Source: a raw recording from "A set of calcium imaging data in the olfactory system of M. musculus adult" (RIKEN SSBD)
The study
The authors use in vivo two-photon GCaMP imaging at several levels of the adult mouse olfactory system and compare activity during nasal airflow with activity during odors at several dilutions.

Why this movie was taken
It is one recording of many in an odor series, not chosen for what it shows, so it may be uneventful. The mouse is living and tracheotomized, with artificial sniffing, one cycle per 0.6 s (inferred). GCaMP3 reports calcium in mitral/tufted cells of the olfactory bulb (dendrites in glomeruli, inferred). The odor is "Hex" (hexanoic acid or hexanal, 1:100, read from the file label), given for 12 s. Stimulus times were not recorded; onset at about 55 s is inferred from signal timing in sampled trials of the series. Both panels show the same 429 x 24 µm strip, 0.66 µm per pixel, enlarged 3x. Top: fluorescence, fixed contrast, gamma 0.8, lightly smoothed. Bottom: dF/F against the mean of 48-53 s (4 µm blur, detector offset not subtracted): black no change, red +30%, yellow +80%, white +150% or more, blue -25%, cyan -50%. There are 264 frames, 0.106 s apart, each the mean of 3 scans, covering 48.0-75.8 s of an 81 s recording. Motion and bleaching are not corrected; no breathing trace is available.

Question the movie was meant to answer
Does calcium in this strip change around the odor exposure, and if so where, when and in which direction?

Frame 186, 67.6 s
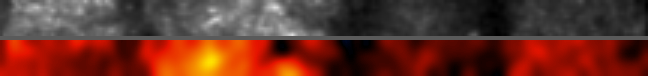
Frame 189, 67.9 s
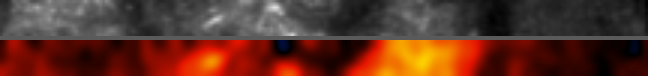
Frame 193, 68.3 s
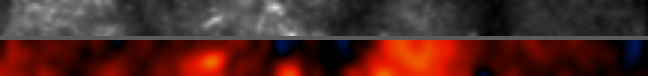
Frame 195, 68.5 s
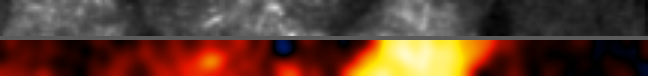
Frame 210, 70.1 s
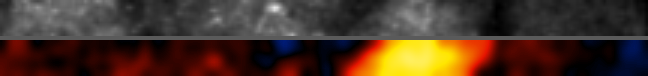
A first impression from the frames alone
Glomerulus is driven more strongly after presumed odor offset than late in the odor, for about 8 s. Seen: calcium in this tuft adapts to a mean near 50% during odor and falls to about 10% at 67.7 s. From 67.9 s it pulses every 0.6 s with crests up to about 140%, and crests are still near 100% at 75.2 s. The brighter tuft meanwhile decays below about 20%. Indicator decay cannot produce rising pulses, and the response stops at the tuft borders. Inference: the drive may be a glomerulus-specific off-response, sensory neurons leaving adaptation or depolarization block as odor dilutes, release of presynaptic inhibition, or residual odor on a high-affinity receptor. Simple odor clearance would not predict more drive at lower concentration unless this input was suppressed at the higher one. The background does not mention post-odor excitation, though other studies describe off-responses in the bulb.

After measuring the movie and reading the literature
A smell channel fires harder after odor ends
In four of four trials in one mouse bulb field, one glomerulus answered a strong odor, faded, missed one sniff as the odor apparently ended, and then responded about twice as strongly as late in the odor on every sniff for about 8 seconds; over-driven sensory neurons recovering as odor clears would explain this, but that cause was not tested here.

The cause cannot be tested with these files: there is no blank, dilution series, odor sensor, valve time or sensory-axon recording, and all four trials are one field at one dilution.

What is seen is solid. A glomerulus is where one class of sensory neuron meets its output cells. In 4 of 4 trials one glomerulus peaks at odor onset and fades to 0.23-0.30 of its peak in about 5 s. It falls through one whole sniff cycle without an upward step (4/4), then pulses at the sniff rhythm at 1.89-2.18 times its late-odor mean (4/4), still pulsing when the clip ends about 8 s later. The rebound is always smaller than the onset peak. Onset and rebound maps match at 0.86-0.94. Movement at offset was at most about 0.5 µm. Averaging three scans, regional means and colour clipping cannot create it, and gray and colour panels agree.

I favour over-driven sensory neurons, at about 60%: strong odor partly blocks firing, and weak residual odor drives them well as it clears. A mouse study I opened, PMC11633753, reports this profile in mitral/tufted dendrites, finds the fading already in sensory axons, and reproduces the rebound with a depolarization-block model. Residual odor has indirect support here: the bright glomerulus keeps a sniff modulation above every pre-odor window in 4/4, though barely in one trial.

Several measurements go against that reading. Left and right tufts show no raised rhythm after offset. Late-odor modulation persists, so block is incomplete. Nothing falls below baseline, unlike the published case. The missed sniff is not predicted. Rebound phase does not separate odor from airflow drive. So a circuit off-response, as suggested in PMC13066794, stays at about 24%, and a delivery fault at about 11%.

What may be left as new is small. During the missed sniff, the tuft on the right flares more than in any of its own 13 late-odor or 10 later cycles, in 4/4. The bright tuft weakens in the same cycle, so no causal link to the silent glomerulus is shown.

The likely source paper could not be read and may plot these trials. I score this as a well-resolved new case of a known phenomenon. The decisive test is the lower dilutions: this explanation predicts sustained responses and little rebound there.

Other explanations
1. Bulb-circuit off-response (release of inhibition), about 24%. For: ON/OFF anticorrelated mouse glomeruli are published, with release of inhibition suggested; the bright tuft shuts off as the rebound begins; the neighbouring right tuft flares during the missed sniff, 4/4. Against: the glomerulus was itself strongly excited at onset, and a sniff-locked drive about 13-17x the pre-odor one is still needed. Not tested.
2. Delivery fault (second pulse, contaminant, adsorbed odor), about 11%. For: no sensor or valve record, and identical 4/4 timing would also fit a repeatable valve event. Against: bright and left tufts do not re-excite. Adsorbed Hex at low dose would merge with the best explanation.
3. Potentiated airflow response, about 4%. For: phase close to the tuft's pre-odor rhythm. Against: left and right tufts' airflow rhythm is mostly reduced, not raised, after odor.
4. Motion, focus, display, scatter or averaging, under 1%: excluded as cause of the rebound.

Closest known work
PMC11633753 (opened, passages), Sci Adv 2024: nearest. Same: mouse mitral/tufted dendrites, strong odor, fading in a sensitive glomerulus and rebound after stimulus end; fading also in sensory axons and not explained by bulb inhibition; depolarization-block model; similar fading with hexyl acetate. Differs: ethyl tiglate, GCaMP6f, head-fixed mice, response below baseline, rebound delay dependent on concentration; no sniff-by-sniff rebound or neighbour flare in the passages I read.
PMC13066794 (opened, passages), iScience 2026: persistent OFF responses in mouse glomeruli anticorrelated with ON, odor timing verified by a sensor; suggests release of inhibition. Differs: mainly population analysis, awake mice.
PMC3578271 (opened, passages): OFF responses in juxtaglomerular neurons, another cell type.
PMC7335155, PMC4672005, PMC9352350 (lists hexanal as activating a sensitive dorsal glomerulus): opened, passages, no matching result there. PMC4585128: word search, no match.
PMC3761593 (odor afterimage): not openable.
Left as possibly new: only the one-sniff failure and the simultaneous flare next door.

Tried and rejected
Colour clipping hides the onset: real, so the gray panel was used; onset exceeds rebound. Spill-over from the bright tuft as cause of the rebound: rejected, it is near baseline then. Different structure moving into view: rejected by map correlation (0.86-0.94). Movement at offset: at most 0.5 µm; larger jumps occur elsewhere (t6 about 73 s, t10 about 61 s, t9 64-67 s). No sniff at offset: rejected, bright (0.21-0.49), left (0.09-0.15) and right (0.34-0.47) still bump in 4/4. Averaging and excerpting: each frame is the mean of 3 scans and my traces are regional means; neither can create a rebound lasting 13 sniffs, but they limit timing to about 0.1 s and could mix cells within the glomerulus. The clip ends at 75.8 s of an 81 s recording, so the rebound's end is unseen. Corrected from my first draft: the bright tuft's post-offset modulation is about 3-5x pre-odor by whole-window fit, and barely above it late in t6.

